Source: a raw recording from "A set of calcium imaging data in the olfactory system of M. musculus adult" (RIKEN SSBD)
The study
In vivo two-photon GCaMP imaging of the adult mouse olfactory system, from sensory neurons to mitral/tufted (M/T) cells, comparing activity during nasal airflow and during odors at several dilutions.

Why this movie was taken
It is one trial of many, in a tracheotomized mouse given artificial sniffing (one cycle per 0.6 s, inferred) and valeraldehyde 1:100 (inferred from the file label). GCaMP3 brightens when calcium rises; the signal is inferred to be M/T dendrites in glomeruli. Both panels show the same 461 x 24 µm strip, 0.66 µm per displayed pixel, enlarged 3x. Top: gray fluorescence, lightly smoothed. Bottom: dF/F against the 48-53 s mean, blurred 4 µm: black no change, red +30%, yellow +80%, white +150% or more, blue -25%, cyan -50%. The 271 frames, 0.103 s apart, each average 3 scans and cover 48.0 to 75.9 s of an 81 s recording. Odor lasts 12 s; onset near 55 s (so end near 67 s) is inferred from other trials, not recorded. No breathing trace; no motion or bleaching correction, so drift can mimic dF/F change. No structure is labelled. The trial was not chosen for its content and may be uneventful.

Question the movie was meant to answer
Does calcium signal in this strip change around the odor period, and if so where, when and in which direction?

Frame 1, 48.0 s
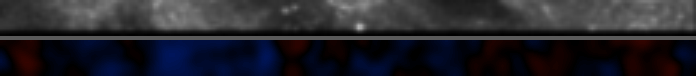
The strip crosses the glomerular layer of the olfactory bulb, where sensory axons carrying the same odorant receptor converge on the dendritic tufts of mitral and tufted (M/T) cells. The broad bright patches are probably GCaMP3-filled tufts within several glomeruli, and the darker gaps between them could be vessels or sparsely labelled tissue. In this circuit, sensory axons release glutamate, M/T dendrites depolarize and calcium enters. Periglomerular and other interneurons limit that excitation and can push M/T cells below their resting activity. Other work shows that airflow alone can drive some sensory neurons mechanically, so artificial sniffing may keep the bulb rhythmically active before odor arrives. Valeraldehyde should then add excitation in glomeruli whose receptors bind it, and perhaps suppression in others.

About 7 s before the inferred odor onset, the M/T dendrites appear to be at their ongoing baseline. One bright patch and its dimmer neighbour sit slightly below their 48–53 s mean, while scattered spots elsewhere lie slightly above it, and nothing approaches a strong response. The broad dip may be a low-calcium phase of the sniff cycle or spontaneous activity in those tufts, but drift or noise could also produce it. Its recurrence every 0.6 s, about six frames, would favour sniff-driven input.

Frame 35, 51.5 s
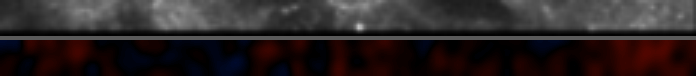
The M/T dendrites show no odor response about 3.5 s before the inferred onset, but mid-strip tufts are already following the artificial sniff. Their calcium swings by about ±3–4% every 0.6 s, too little to pick out at single moments, while the far end carries only about ±1%. Sideways tissue motion at this rhythm is only a few hundredths of a micrometre, so it cannot easily produce the swing, though a tiny change in focus could. Airflow itself is the likelier drive: in awake mice, nasal airflow helps sustain resting activity that differs between glomeruli (PMC13116878).

Slower, irregular events ride on this ripple. The tufts in the bright patch that started low recovered, rose to about +7% near 50.0 s and +10% at 51.2 s, and are now back near baseline. The far-end tufts went from slightly high to low and are now mildly raised, out of step with that patch. Spontaneous input to separate glomeruli could produce these events, but so could noise. Any odor response must clearly outlast or exceed them.

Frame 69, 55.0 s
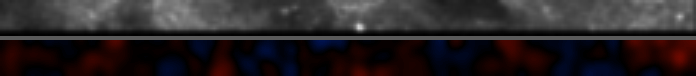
The M/T dendrites reach the inferred odor onset without a clear odor response, and their calcium still fluctuates weakly and locally. The clearest slow change was in the mid-strip tufts around the small bright spot. They rose to about +10% at 52.6 s, had partly fallen back by 53.3 s, sat about 5% below their mean at 53.5–54.2 s, and are now near baseline. A brief spontaneous burst of input to one glomerulus, followed by GCaMP3's decay, would fit this time course. Local inhibition might explain the later dip, but a slight focus shift is just as plausible. The first patch made a similar brief rise, about +11% at 54.2 s.

The far-end tufts are mildly raised again, no more than at 51.5 s, before any odor, so this rise cannot be credited to valeraldehyde; only a sustained or larger increase would suggest it. Underneath these local events, the mid-strip ripple continues at about ±2–3% every 0.6 s, while the far end barely shares it. Sniff-timed drive before odor is therefore real in appearance but uneven between glomeruli, as expected if receptors differ in sensitivity to airflow.

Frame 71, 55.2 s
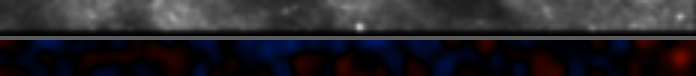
The M/T dendrites show no odor response in the first 0.2 s around the inferred onset; their calcium stays within its earlier fluctuations. The small bright spot in the far-end tufts was mildly raised, lost nearly all of that rise within 0.1 s, then regained it 0.1 s later. GCaMP3 typically takes hundreds of milliseconds to decay, so calcium in a dendrite is unlikely to account for such a quick drop. The spot itself dimmed and sharpened again, which suggests slight tissue movement or noise, so its contribution to the far-end rise at 55.0 s is weaker evidence of activity than that note implied.

The faint patchy dips between the bright patch and mid-strip are equally small and do not establish inhibition. The silence does not yet argue against a valeraldehyde response: odor must reach the epithelium on an inhalation, activate the sensory neurons' cAMP cascade and drive glutamate release before M/T calcium rises, and the onset time is itself uncertain.

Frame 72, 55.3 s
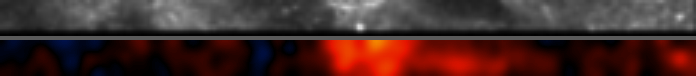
The mid-strip M/T tufts abruptly enter a high-calcium state, probably the start of the valeraldehyde response. Within one 0.1 s frame they go from near baseline to roughly +40–60%, well beyond any earlier fluctuation in the notes. The strongest rise spans about 60 µm, a plausible width for one glomerulus. A near-synchronous volley from its sensory axons, arriving on one inhalation, would raise calcium across the tuft this quickly.

The small bright spot stays in place and rises proportionally less than the tissue around it, so its movement cannot explain the change. The dimmer tissue on the far-end side rises too, by about 30–40%. That could be a second glomerulus, dendrites outside the tuft or out-of-focus light, and its low resting fluorescence exaggerates dF/F. The first bright patch barely changes, so excitation is selective, while the far-end spot's rise resembles its earlier fluctuations. Persistence over further sniffs would separate odor drive from a spontaneous burst.

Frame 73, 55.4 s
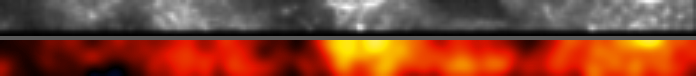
Excitation now spreads to M/T tufts along most of the strip, so several glomeruli are probably being recruited within one inhalation. The mid-strip tufts, which led, climb further to about +70–90%. The far-end tufts jump from near baseline to roughly +45–60%, with a hotter spot near +80%, and their fine dendritic texture brightens in place, which favors calcium entry over tissue shift.

The roughly 0.1 s lag fits glomeruli with different onset latencies. In other work, stronger or higher-affinity receptor input tends to recruit its glomerulus earlier in a sniff, though lateral excitation or slower rise to detection could also delay the far end.

The bright patch on the other side of mid-strip rises too, by about 25–35%, while the tissue beyond it changes little. The selectivity I inferred at 55.3 s was therefore partly a difference in timing. The weaker rises may include out-of-focus light, and only persistence can confirm odor drive.

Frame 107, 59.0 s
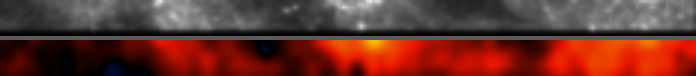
The M/T tufts now respond sniff by sniff, with peaks that fade quickly, which supports repeated valeraldehyde input over a single spontaneous burst. Mid-strip and far-end tufts pulse together every 0.6 s. Mid-strip averages about +108% at 56.2 s, then peaks at +94, +81, +68 and +59% by 58.5 s. The far end, despite its later start, reaches about +130% at 56.2 s and falls to +64% peaks by 58.0–58.6 s. Calcium signal drops by roughly 30–60 points between these pulses, so GCaMP3 still follows each sniff.

The first patch peaks earlier and lower, near +65% at 55.6 s, and shrinks to pulses of about +32–36% by 57 s. The dimmer tissue beyond it rises to about +30% at 55.6 s and has nearly returned by 59 s.

With odor inferred still present, the shared decline suggests adaptation. In other work on M/T glomerular signals, a long odor pulse reduced later responses mainly through adaptation of sensory neurons (PMC4585128); interneurons curbing glutamate release could add to it. The tissue slides by about 1–1.5 µm here without following the sniff, so it does not explain the pulses. Small dips in dim tissue do not establish inhibition.

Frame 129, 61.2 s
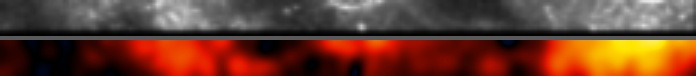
The M/T tufts are re-excited on every sniff, so valeraldehyde input continues rather than fading away. The far-end tufts average about +79% at 59.3, 59.8 and 60.4 s and +94% at 61.0 s, falling to about +41–47% between. They are therefore stronger than at 58.0–58.6 s, while mid-strip stays at peaks near +42–49%. The early decline was not the start of a steady loss, at least at the far end.

The first patch pulses too, between about +16–22% and +42–45%, but peaks roughly 0.15 s later than mid-strip. Mid-strip and far-end tufts rise within 0.05 s of each other, so the glomeruli share one 0.6 s cycle at two main phases. Two other trials of this odor, in which the same strip barely moves, show the same pulses with the same lag, which makes tissue movement an unlikely cause.

Later sensory input or feedforward inhibition could delay the first patch. In other work, M/T cells varied in inhalation-linked latency more than their sensory input did, and rapid inhibition by glomerular interneurons was a proposed reason (PMC6597857).

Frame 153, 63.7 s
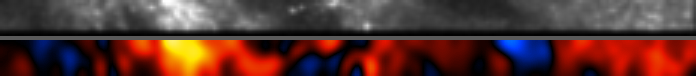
The M/T tufts keep answering each sniff while the tissue begins to slide. The far-end tufts average about +94% at 61.6 s, +87% at 62.2 s and +86% at 62.8 s, with mid-strip peaking near +39–44% in step. The first patch again follows about 0.15–0.2 s later, near +56% at 61.7 s, +42% at 62.4 s and +51% at 63.0 s. This unbroken 0.6 s spacing strengthens the sniff-driven reading, although no breathing trace confirms it.

The tissue slides toward the far end from about 62.3 s, by roughly 2 µm at 63.4 s, and then jumps to about 4.4 µm by 63.7 s. The bright mid-strip arc mostly disappears and far-end dendritic texture fades. The far-end and mid-strip lows at 63.7 s fall where a sniff trough is due, as the later-phased first patch reaches about +65%, so the timing is probably physiological. Their depth, and the first patch's height, may owe something to displacement and refocusing.

The new dip beside the far-end tufts appears with the jump, and two trials with little movement lack it. It is therefore displacement, not inhibition.

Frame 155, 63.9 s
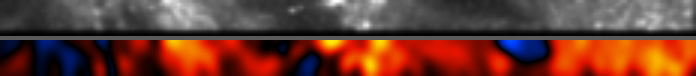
The mid-strip and far-end M/T tufts are probably being re-excited, so valeraldehyde input likely outlasts the movement. Mid-strip begins to rise by 63.8 s and reaches about +50–80% by 63.9 s. The far-end tufts barely change at first, then jump from roughly +30% to +45–65% in the last 0.1 s. This repeats the order seen at 55.3–55.4 s, consistent with a shorter response latency in mid-strip, though one repeat is thin evidence.

The small bright spot and neighbouring dots shift by only about 1 µm, so sideways sliding cannot easily explain these rises. However, far-end puncta also sharpen, so refocusing may contribute and the percentages remain unreliable. The first patch falls from about +80–90% to +50–60%, either because its calcium cycles at another phase or because it leaves the focus that brightened it. The dip beside the far-end tufts persists, probably because the tissue is still displaced from its baseline position; it does not establish inhibition.

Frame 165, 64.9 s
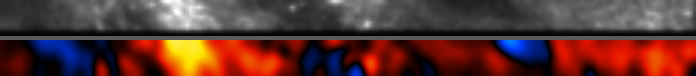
The M/T tufts remain under valeraldehyde drive, pulsing on each sniff in two phases. The far-end tufts average about +58% at 64.0 s, fall to +27% by 64.3 s, rebound to +57% at 64.6 s and drop to +25% at 64.9 s. Mid-strip follows the same timing more weakly. The first patch peaks later, near +55% at 64.1–64.2 s and about +60% at 64.7–64.9 s, with its centre close to +100%, so it is still high while the others fall. These intervals fit the 0.6 s sniff cycle, and the lag could reflect later receptor input or slower escape from local inhibition.

The tissue stays displaced by about 3–5 µm and shifts by 1–2 µm, so movement may shape the apparent sizes. It does not pace the pulses, however: the same rhythm and order appear in trials of this odor where the strip hardly moves. Mid-strip's last fall, from about +35% to +10% in 0.3 s, is no faster than falls in those stable trials, so it is probably a genuine sniff trough, deepened locally where the arc has left focus. It does not show inhibition.

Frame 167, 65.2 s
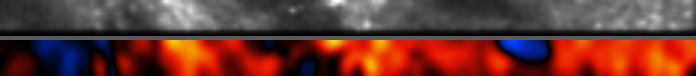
The mid-strip and far-end M/T tufts are probably being excited by the next sniff while the first patch relaxes, so the staggered alternation continues. Mid-strip climbs from about +10% to +35% on average in two frames, with patches near +70%, and the far-end tufts rise from about +25% to +36%. This comes about 0.6 s after their 64.6 s high, one inferred sniff cycle, which fits renewed sensory-axon glutamate release under ongoing valeraldehyde.

The first patch falls over the same moments, from about +61% to +37% on average, a decline that calcium clearance and GCaMP3 decay could plausibly produce.

The bright mid-strip arc returns and a far-end punctum sharpens, so refocusing may add to these rises. It is unlikely to create the alternation itself, because trials of this odor with almost no movement show it with the same order. The dip beside the far-end tufts barely changes despite this cycle, as expected of displaced tissue, so it still gives no evidence of sniff-timed inhibition.

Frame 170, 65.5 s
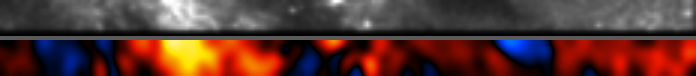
The M/T tufts swing into the opposite part of their cycle: the first patch is probably re-excited while mid-strip and the far end relax. The first patch climbs over about 0.3 s from around +37% to +68% on average, with its centre at roughly +90–130%, about one inferred sniff after its 64.7–64.9 s high. This supports continuing valeraldehyde input that peaks later here. Once the weakest responder, this patch is now the strongest, perhaps because its input builds over sniffs or local inhibition weakens, though its focus has also changed since baseline. In other work, glutamate input to some glomeruli grows over successive inhalations while in others it adapts (PMC8059884).

The far-end tufts fall to about +18% and mid-strip to about +14%. Spent input, calcium clearance and GCaMP3 decay can account for most of this: tufts in trials with almost no movement fall as fast between sniffs. A far-end punctum sharpens as its surroundings dim, so refocusing may deepen the low. Inhibition between these glomeruli could contribute to such a seesaw, but nothing here demonstrates it.

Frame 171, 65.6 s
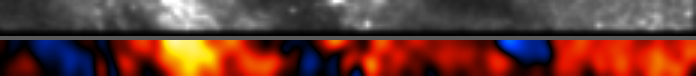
The far-end M/T tufts are probably being re-excited by the next sniff, so valeraldehyde input likely continues at 65.6 s. Within 0.1 s they rise from about +18% to +32% on average, with patches up to about +60%, roughly 0.4 s after their 65.2 s rise; a peak in the next frame or two would fit the inferred 0.6 s cycle. Their puncta stay in place and brighten along with the surrounding dendritic tissue. That favors calcium entry over sideways movement, though refocusing could still contribute.

Mid-strip tufts start upward in the same frame, from about +14% to +21%. This gain is smaller, but so are mid-strip's pulses now, so one frame neither supports nor weakens the latency order suggested at 63.9 s. Dim tissue between mid-strip and the far end also gains modestly, perhaps from weakly labelled dendrites or out-of-focus light.

The first patch holds near +70% on average, and +80–120% at its centre, as the far end rises, so the two need not alternate strictly. A lag shorter than half a sniff, with slow GCaMP3 decay, could produce that overlap, and it gives no support for mutual inhibition.

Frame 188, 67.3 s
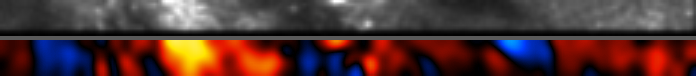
The far-end M/T tufts fire one unusually strong response and then smaller sniff-timed ones, while the first patch keeps pulsing at its own phase. The far end jumps to about +95% at 65.8 s as its puncta and dendritic texture brighten in place. The tissue hardly slides during this jump and mid-strip makes only its usual small pulse, so a strong, separate input to the far-end glomerulus is likelier than a field-wide shift. Further highs follow at 66.4 s (about +58%) and 67.0 s (+37%), and the far end is falling again at 67.3 s. Mid-strip shares both, near +32–34%.

The far-end loss need not be adaptation, inhibition or an early odor offset. The tissue slides further as it happens, from about 4.4 to 6 µm, and two trials with almost no movement keep far-end pulses near +60–70% until 66.9 s. Displacement probably exaggerates the decline here.

The first patch dips to about +28% at 66.3 s, pulses to +54% at 66.6 s, dips to +33% at 66.9 s and returns to about +56% by 67.3 s, with its centre near +100%. Its excitation is therefore repeated rather than held.

The neighbouring dip shrinks when the far end flares, probably through light spreading across the border rather than released inhibition.

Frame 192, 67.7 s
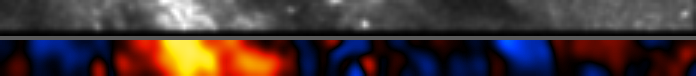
The far-end and mid-strip M/T tufts lose their drive just after the inferred odor end, while the first patch is excited again. The far end falls from about +20% at 67.2 s to +4% at 67.7 s, mid-strip settles at baseline, and both miss the pulse expected near 67.6 s. The tissue slides back by about 2 µm at 67.4 s, yet trials of this odor with almost no movement show the same fall at the same time. Ending of valeraldehyde input is therefore the best explanation, with calcium clearance and GCaMP3 decay setting its speed.

The first patch eases only to about +50% by 67.5 s, then climbs to about +75% on average, its dendritic texture brightening in place. The tissue is nearly still during this climb, so it is probably calcium. Its receptors may still be driven by odor lingering in the mucosa, its M/T cells may outlast their input, or they may be released from inhibition as neighbouring glomeruli fall silent.

The shallow, patchy mid-strip dips are too new to establish suppression.

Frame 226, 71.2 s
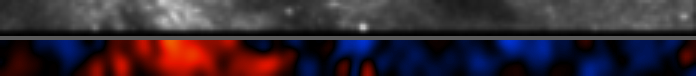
The first patch's M/T tufts are excited most strongly after the inferred odor end, then wind down sniff by sniff. Their pulses average about +99% at 67.9 s, +106% at 68.6 s and +100% at 69.2 s, then +88, +71 and +55% by 70.9 s, with drops of about 20–40 points between; they are near +28% at 71.2 s. The 0.6 s rhythm therefore continues without odor-driven pulses elsewhere. A decline over more than two seconds is slower than GCaMP3 decay alone, so excitation fades gradually. Valeraldehyde lingering in the mucosa, persistent M/T firing or lost inhibition could each explain this.

Two trials with almost no movement also show this patch outlasting odor, but only near +30–43%. The tissue slides to about 5 µm here as the patch peaks, so displacement probably inflates the surge.

Mid-strip and the far end settle 2–6% below baseline. Mid-strip's deficit arrives within a second of the odor's end and is as large in the stable trials, so displacement and slow bleaching are poor explanations; weaker airflow drive or post-odor suppression fit better. The far-end deficit is small enough to be slow drift. The neighbouring dip deepens with the slide, supporting movement over inhibition there.

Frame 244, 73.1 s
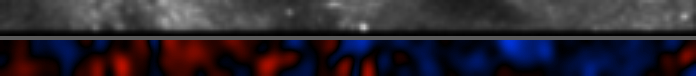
The first patch's M/T tufts are probably still receiving sniff-timed input, but each pulse is weaker, so their prolonged response is finally ending. They average about +50% at 71.4–71.6 s, drop to about +20% by 71.9 s, rebound to about +33% at 72.2 s, rise only slightly at 72.8 s, and are near +8% at 73.1 s. The 0.6 s spacing matches the inferred sniff cycle.

Airflow alone is an unlikely source of pulses this large, since this patch's sniff-timed swing before odor was only about ±2%. Valeraldehyde clearing from the mucosa, with declining receptor activation at each sniff, fits better. A small dot near this patch appears at 71.6 s, indicating some refocusing, but it persists at 71.9 s while the patch dims, which favors real calcium pulses.

Mid-strip and the far end stay slightly below baseline. Mid-strip still carries a faint 0.6 s ripple of about ±2%, at a different phase from the first patch, as it did before odor; the far end carries less. The large late drive therefore looks glomerulus-specific, while airflow probably keeps a weak rhythm elsewhere. The neighbouring dip persists throughout, which still does not establish inhibition.

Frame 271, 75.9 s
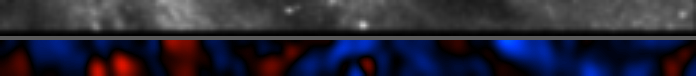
The first patch's M/T tufts return almost to rest, so the valeraldehyde response is essentially over about 9 s after the inferred odor end. Their sniff-timed pulses shrink without stopping abruptly, averaging about +19% at 73.4 s, +16% at 74.0 s, +15% at 74.5 s and +8% at 75.2 s. The lift at 75.9 s, about +6%, is within pre-odor fluctuations. This looks like input fading over many sniffs rather than a single last volley, though gradual recovery of the M/T cells would look similar.

Mid-strip and the far end remain about 4–6% below baseline. A small focus or position change persists, as the tissue is still displaced by about 2 µm, but mid-strip's deficit is as large in trials where the strip barely moves. Its abrupt start and flat course fit reduced sniff-driven or resting input after odor better than bleaching, although neither is excluded. The far-end deficit could be slow drift.

The neighbouring dip outlasts the excitation almost unchanged and is absent in the stable trials, which favors lasting displacement over inhibition. The trial therefore supports glomerulus-specific excitation with different durations and a small post-odor loss in mid-strip, but no inhibition during odor.

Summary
In these olfactory bulb glomeruli, sensory axons excite M/T dendrites, calcium enters and GCaMP3 brightens. From 48.0 to 55.2 s the tufts stayed near rest, but mid-strip already swung by about ±3% every 0.6 s, probably with airflow. At 55.3 s mid-strip rose abruptly, and the far end and first patch followed about 0.1 s later. Regional averages reached about +108% in mid-strip and +130% at the far end at 56.2 s, and +65% in the first patch at 55.6 s. Every region then pulsed on each 0.6 s sniff until about 67 s. Peaks fell over the first 3 s, probably through adaptation, then held or partly recovered. Mid-strip and the far end rose within 0.05 s of each other, while the first patch lagged by about 0.15 s, and by more later.

Tissue displacement from about 62.3 s, up to 6 µm, made later sizes less reliable. After 67.0 s mid-strip and the far end stopped pulsing and reached baseline within a second. The first patch instead surged to about +106% at 68.6 s, faded in 0.6 s pulses and was almost at rest by 75.5 s. Lingering odor, persistent M/T activity or lost inhibition could explain this tail.

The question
Yes: calcium increases strongly around the inferred odor period. The frames at 55.3–56.2 s show excitation in mid-strip, the far end and the first patch, far above the roughly ±10% fluctuations of 48.0–55.2 s. Pulses continue to 67.0 s, and frames at 67.7–69 s show the first patch alone still rising. Three other trials of this odor start within 0.1 s of the same time, in the same order, so stimulus-locked drive is well supported, although no odor or breathing trace gives a true latency.

No secure decrease occurs during odor. The dip beside the far end appeared with displacement and is absent in trials with little movement. After odor, mid-strip settles about 5% below baseline. All four trials show this, so displacement is not the cause; reduced drive or suppression is likelier than bleaching, but unproven.

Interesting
1. The first patch outlasts odor and peaks after it. Confidence is high for the long tail, which all four trials show, but low for the size of the surge: two trials with almost no movement reach only about +30–43% after odor. Lingering receptor input or release from inhibition could cause it. Imaging sensory-axon and M/T calcium together, with a structural label, would separate these.

2. Glomeruli share the sniff rhythm at different phases. The first patch lags mid-strip by about 0.15 s in all four trials, and mid-strip's pulses come about 0.07 s earlier in the cycle with odor than with airflow alone. Confidence is high for sniff-timed pulsing and the lag, moderate for airflow as the pre-odor drive because slight focus changes were not measured, and low for inhibition as the cause. Recording airflow, removing it, and blocking GABA receptors locally would test this.

3. Mid-strip leads the far end by about 0.1 s at onset in all four trials, yet the far end peaks at least as high, so latency and strength may be partly independent. During later pulses the lead shrinks to about 0.04 s. Faster imaging across concentrations, aligned to inhalation, would test it.

